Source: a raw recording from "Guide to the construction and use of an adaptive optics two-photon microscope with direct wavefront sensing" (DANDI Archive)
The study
A methods study of a two-photon microscope that measures the distortion of light by tissue, using a guide star of dye in the blood serum, and corrects it with adaptive optics. Demonstration recordings were made in the barrel cortex of living mice.

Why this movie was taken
It is one of a set of demonstration recordings, not chosen for its content, and may be uneventful. It shows thalamocortical axons and boutons (presynaptic terminals) in layer 4 of a 70-day-old male wild-type C57BL/6 mouse. Grey is iGluSnFR3 fluorescence (970 nm excitation), brighter where glutamate is released. The label "5hz" probably means 5 Hz whisker stimulation, but stimulus type and times are not stored. One panel, about 30 by 15 µm (0.0625 µm pixels, enlarged 4x from 0.25 µm). It is a 4 s excerpt, starting about 10 s into a 60 s recording; 5 raw frames (248 per s) are averaged, so frames are about 20 ms apart and a 5 Hz cycle would span about 10 frames. Light smoothing, fixed contrast; no motion or bleaching correction was added for this clip. Orientation may be rotated or mirrored.

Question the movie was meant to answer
Can glutamate signals of single boutons be resolved in layer 4, and do they change over time, with any rhythm related to the labelled 5 Hz?

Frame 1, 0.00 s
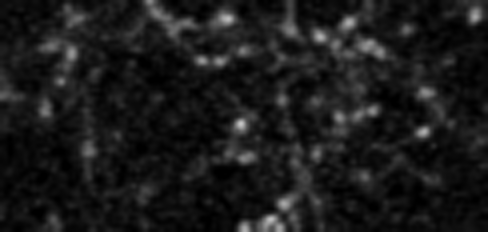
Thalamic neurons send these axons from the whisker-relay nucleus into layer 4 of barrel cortex, where each axon strings together boutons that excite cortical neurons. When a spike reaches a bouton, calcium enters and vesicles may fuse, because release is probabilistic; the glutamate clears from the cleft within milliseconds. iGluSnFR3, displayed on the outer axonal membrane, brightens as it binds that glutamate and, in other work, dims over tens of milliseconds, so a 20 ms frame should catch a release event but blur its onset. If whisker deflections at 5 Hz are driving the thalamus, boutons should tend to flash about every 200 ms, with failures and adaptation making some cycles weak or silent.

Here the axons are sparsely labelled and resolved down to single boutons: bright swellings about a micrometre across sit in rows, such as the chain of three in the close-up, and fainter thin shafts run between some of them. The dark areas are neuropil and perhaps cell bodies that lack the sensor. Boutons differ in brightness, but one frame cannot separate released glutamate from resting fluorescence, since a swelling also packs more sensor-bearing membrane into the focal spot. This frame therefore maps candidate release sites, and their activity is still unknown.

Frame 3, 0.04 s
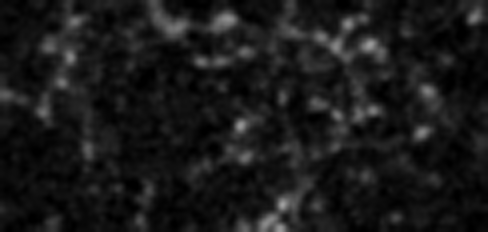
No bouton shows a convincing release event over these 40 ms. The isolated bouton near the middle brightens slightly, then dims. That could be glutamate unbinding from iGluSnFR3, but several other boutons also fade by the last frame, and the change is close to frame-to-frame flicker.

Thin shafts flicker too. The axon segment linking the boutons at the upper right becomes more continuous, a faint shaft appears between the right-hand boutons, and others fade. Axons cannot grow or retract this fast, and release at one bouton should not redraw whole shafts. Too few photons per frame is the likeliest reason: a dim, thin axon is drawn by few of them, so it breaks up and reforms. The tissue itself holds nearly still, shifting sideways by less than 0.05 µm, a small fraction of a bouton; a slight shift in depth is harder to exclude.

The faintest axons are therefore mapped unreliably in any single frame. A release signal would have to brighten a bouton well beyond this flicker, while its shaft and silent neighbours stay steady.

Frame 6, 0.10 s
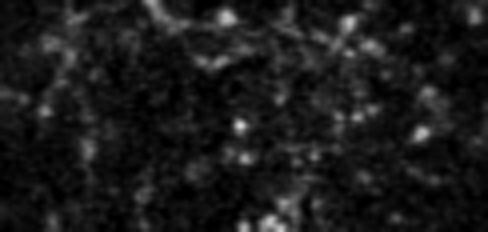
Several boutons may be starting to release glutamate together at 0.10 s, though the rise is still small. The top-centre, brightest upper-right and isolated right-hand boutons brighten by roughly a third to a half over the previous frame, and the lower left-hand bouton also rises a little, while the nearby chain of three hardly changes. A thalamic volley could produce this pattern: a near-synchronous spike reaches many boutons, only some release vesicles, and iGluSnFR3 reports those. If the spike came late in this 20 ms frame, only the foot of the response would be caught.

The isolated central bouton is weaker evidence. It brightens without moving, but it had already started to do so at 0.08 s, and it was equally bright earlier, when nothing else rose, so this is probably flicker. Thin shafts also keep breaking up and reforming, as expected of dim axons drawn by few photons, and the boutons do not shift sideways, so refocusing is a less likely cause of the brightening. The next few frames should help: bound sensor should dim over tens of milliseconds with the bouton staying in place, and stimulus-driven release should tend to recur about 200 ms later.

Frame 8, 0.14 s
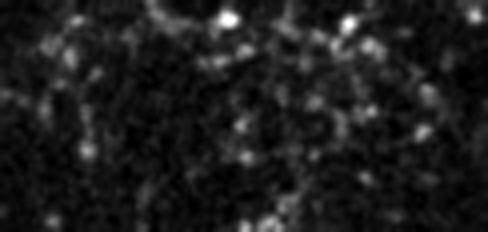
Many boutons on separate axons now brighten together, the pattern expected of a thalamic volley releasing glutamate. Between 0.10 and 0.12 s, the top-centre bouton, the right end of the nearby chain, several boutons along the upper-right axon and a lower bouton on the left-hand axon all brighten, the last of them about twofold. By 0.14 s most have partly dimmed, though the top-centre bouton stays well above its earlier level. A rise within a frame or two and a slower fall are what iGluSnFR3 should show as glutamate binds, clears and unbinds. Bouton-to-bouton differences could reflect probabilistic release.

The central bouton I singled out at 0.10 s does not take part: it gains nothing more as the others rise, then dims, so its earlier brightening was probably flicker.

A refocusing jolt is an unlikely mimic. The boutons shift sideways by less than 0.05 µm, and some swellings flare while others, and most shafts, hardly change. A small spot right of the centre lights up with the rest, so it is probably another bouton. Recurrence in the same boutons near 0.32 s would favour 5 Hz drive.

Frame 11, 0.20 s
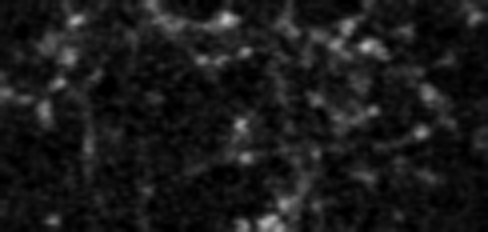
The boutons that flared at 0.12 s mostly settle over the next 60 ms, as expected if their glutamate has cleared and iGluSnFR3 is unbinding. The top-centre bouton is the best case: it dims in place, most steeply between 0.14 and 0.18 s, while the shaft leading to it stays visible and even becomes more continuous by 0.20 s. Loss of focus would more likely have dimmed both. The brightest upper-right bouton also falls, whereas its neighbour along the same axon changes much less, so the decline is bouton-specific rather than a fading of the whole field.

The lower bouton on the left-hand axon follows the same course. It falls a little further in every frame and by 0.20 s is back near its level before the flare, so it is a good member of the volley. At rest it holds so little bound sensor that it is hard to tell from the thin shaft it sits on, which is why the axon now looks like a plain line there. Faint shafts elsewhere keep flickering, probably from photon noise. No new synchronous brightening occurs here; a return near 0.32 s remains the test for 5 Hz drive.

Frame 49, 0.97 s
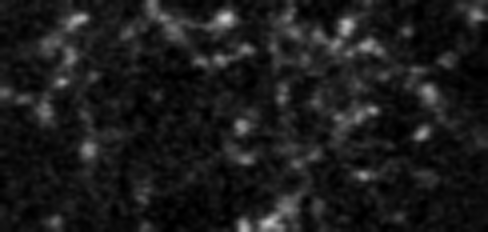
The thalamic axons are releasing glutamate in a regular train of near-synchronous volleys, one about every 200 ms. The return expected near 0.32 s comes on time and is strong, and further volleys follow at about 0.52, 0.73 and 0.91 to 0.93 s. Boutons on apparently separate axons flare within a frame or two of each other, then lose about half of their rise in the next 20 to 30 ms, staying in place, as expected when glutamate clears and iGluSnFR3 unbinds. This rhythm matches the labelled 5 Hz, so whisker drive is the likely cause.

Single boutons respond differently from volley to volley. The lower left-hand and brightest upper-right boutons flare every time. The isolated right-hand bouton flares strongly at 0.32 s but only modestly at 0.52 s. At 0.91 s an upper bouton on the far right gives its largest flare so far while the top-centre bouton gives its weakest. In the short right-hand row, the middle bouton flares then while its end neighbour does not, and the central bouton again shows no clear response. Vesicle release varying or failing at individual boutons could explain this; refocusing would hardly pick out different boutons each time.

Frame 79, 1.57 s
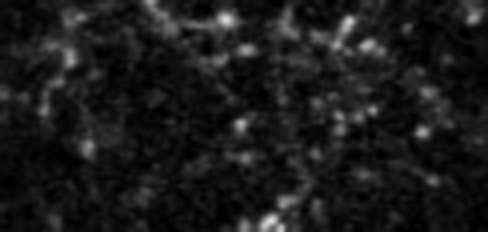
The thalamic axons keep to the beat, with volleys of glutamate release at about 1.11, 1.31 and 1.51 s. In the last of these, boutons stay near baseline until 1.49 s, then the top-centre bouton, the right end of the chain of three, an upper-right pair, the lower left-hand bouton and an isolated right-hand bouton flare together. They fade in place by 1.57 s, with the chain's end bouton still above its earlier level, as expected of glutamate unbinding from iGluSnFR3. Shafts do not brighten to match, which argues against refocusing.

The same boutons recur, but in different strengths. The top-centre bouton answers all three volleys about equally. The chain's end bouton responds at about half strength in the first, and the isolated right-hand bouton is strong in the first and third but barely rises in the second. Because the axons' other boutons still fire, local variation in vesicle release explains this better than a missing spike volley, although a spike could still be absent from one axon. The right-hand row responds weakly throughout. The central bouton again shows no clear response; its axon may carry different input, or its release probability may be low.

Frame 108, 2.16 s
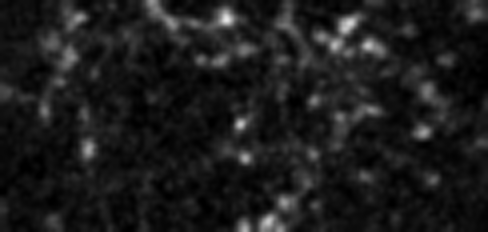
One group of boutons now releases glutamate off the beat, a clear departure from the 5 Hz rhythm. At 1.67 s, about 45 ms before the next volley peaks, three widely separated boutons flare in the same frame while the rhythmic boutons stay low: one on the thick shaft left of the top-centre bouton, one just above the cluster at the bottom, and the end bouton of the short right-hand row. These three had barely followed the rhythm before. They are probably branches of one axon, or of axons sharing an input, carrying spikes unrelated to the stimulus. Their slow fade, over about 100 ms in the first two, may mean several spikes.

The rhythmic boutons then keep time, with volleys at about 1.71, 1.92 and 2.12 s. The lower left-hand bouton and the brightest upper-right bouton respond fully to all three, with no sign of progressive vesicle depletion. The chain's end bouton is less reliable: it gives one of its largest flares at 1.92 s and barely responds at 2.12 s. Probabilistic release probably explains this. By 2.16 s most are fading as iGluSnFR3 unbinds. The central bouton shows no clear flare with any of them.

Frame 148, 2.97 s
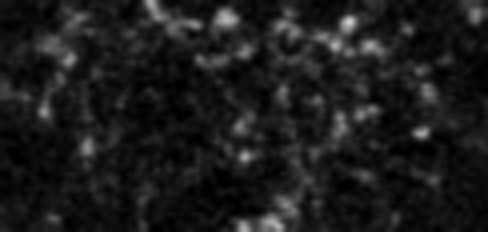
The thalamic axons deliver four more volleys, at about 2.32, 2.52, 2.72 and 2.92 s, still one per 200 ms and with no overall decline in glutamate release. The glow of the top-centre bouton at 2.76 s is the tail of the strong 2.72 s volley. Most boutons then stay low until 2.88 s and flare between 2.90 and 2.93 s.

Off-beat release also returns. At 2.26 s, midway between an earlier volley and the next, two of the boutons that fired out of turn at 1.67 s flare again, on the thick shaft and above the bottom cluster. The isolated right-hand bouton flares with them and stays bright for about 100 ms, into the 2.32 s volley. One release would fade faster, so a burst of spikes is likely there. That bouton normally follows the rhythm, so its axon probably carries both driven and spontaneous spikes.

In the 2.92 s volley the right-hand bouton peaks one frame before the top-centre bouton. A single 20 ms step is too small to read as late release, since the scan reaches the two at different moments. A bouton right of the central one rises with the volley, as it often has before. The central bouton brightens only modestly.

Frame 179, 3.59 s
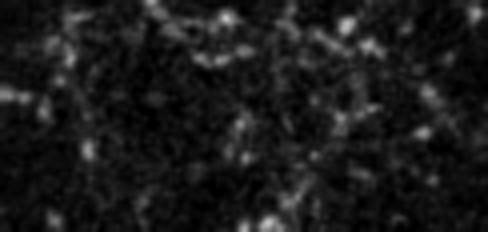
The thalamic axons release glutamate in three more volleys, at about 3.13, 3.33 and 3.51 to 3.53 s, so transmission shows no obvious rundown. Boutons stay low just before the last one, at 3.49 s. At 3.51 s the top-centre bouton, the right end of the chain of three, the lower left-hand bouton, the isolated right-hand bouton and the brightest upper-right bouton have flared together. The right-hand bouton dims clearly by 3.55 s, while the top-centre and left-hand boutons fade mostly afterwards. By 3.59 s most are near their earlier levels, as expected once glutamate clears and iGluSnFR3 unbinds.

The rhythm has now run for eighteen volleys without a missed beat, which makes 5 Hz whisker drive the likely cause, though stimulus times remain unknown. In other barrel-cortex recordings, rhythmic air puffs to the whiskers produced time-locked release from thalamocortical boutons in the same way (PMC10250197).

The central bouton brightens modestly with these volleys, so it may respond weakly. A small bouton to its right peaks late, at 3.55 s, as it did after the 1.71 s volley, although it was prompt at 0.12 s. Delayed release or a second spike is possible, but its signal is small.

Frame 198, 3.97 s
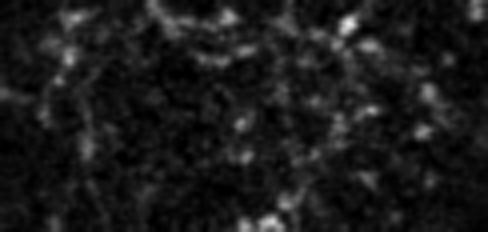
The thalamic axons close the excerpt with two more near-synchronous volleys of glutamate release, at about 3.71 and 3.91 s. Boutons are low again through 3.89 s. At 3.91 s the brightest upper-right bouton, the chain's end bouton, the lower left-hand bouton and another higher on the left side flare together. This onset falls 0.2 s after the last volley and about 3.8 s after the first, one and nineteen 200 ms cycles, so release is still on the same grid. 5 Hz whisker drive remains the likely cause, without stimulus times to confirm it.

Decay differs between boutons. The lower left-hand and chain-end boutons have dimmed sharply by 3.95 s, whereas the upper-right bouton is still elevated at 3.97 s. More vesicles released, or further spikes, could explain that.

The top-centre bouton, which answered every earlier volley including the one at 3.71 s, barely brightens. Boutons all around it flare, so this looks like a failed release, or a missing spike in its axon. The central bouton does not flare either, so any response it has is weak and inconsistent.

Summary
Thalamic axons carry spikes from the whisker-relay nucleus into layer 4, where calcium entry at each bouton can trigger glutamate release. iGluSnFR3 on the axon brightens as it binds this glutamate, then dims as glutamate clears and unbinds. After a quiet start, boutons on apparently separate axons flared near-synchronously at about 0.12 s. Twenty such volleys followed each other every 200 ms, the last at 3.91 s, with none missing. Each rose within a frame or two and lost about half its height in the next 20 to 30 ms.

More than half of about 55 bright sites took part, with differing reliability. The lower left-hand and brightest upper-right boutons flared in all 20 volleys, the top-centre and chain-end boutons in 19, and the middle bouton of the right-hand row in about 13. Flares were on average about as large at the end as at the start in most, so release had no clear rundown. Any early depression would have come before this excerpt, which starts 10 s into the recording. A few boutons ignored the beat and flared together at 1.67 s, and two of these again at 2.26 s. Dim shafts flickered throughout, probably from photon noise.

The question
Yes for resolution and rhythm; only partly for their cause. Single boutons are resolved, and their signals rise and fall in place while neighbours differ. The 0.10 to 0.14, 1.49 to 1.57 and 3.49 to 3.59 s frames show this best. The rhythm is 5.0 Hz, in the kymograph bouton and across the field. Sideways movement stays below 0.05 µm and does not follow the beat, and some boutons lack it, so movement is a poor explanation, though axial shifts are not fully excluded. In other work, rhythmic air puffs to the whiskers drove time-locked release from such boutons (PMC10250197). Whisker drive is therefore likely, but unproven here without stimulus times.

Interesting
First, boutons vary from volley to volley largely independently of one another, which points to local, probabilistic release rather than a shared waxing and waning of thalamic drive. The lower left-hand bouton never failed; it may have several release sites or high release probability, or receive several spikes per cycle. The spot at the upper end of the kymograph, about 2 µm along the same axon, is probably a second bouton: it flares smaller but in nearly every volley, with a dark gap between the two. I am fairly sure of the reliability, not of its cause. Lowering calcium while recording thalamic spikes would test it.

Second, three distant boutons fired together off the beat at 1.67 s, and two did so again at 2.26 s, when the isolated right-hand bouton joined and stayed bright for about 100 ms. They may belong to one axon tuned to another whisker, or to a spontaneously active cell firing bursts. I am sure of the events and moderately sure that the boutons share input. Tracing the axons in depth and deflecting single whiskers would tell.

Third, the central bouton stays bright with at most a weak response, about a tenth or less of its brightness. Its axon may prefer another whisker or direction, its release probability may be low, or glutamate may reach it from neighbours. I am moderately sure it differs. Averaging many stimulus-locked trials would separate these.

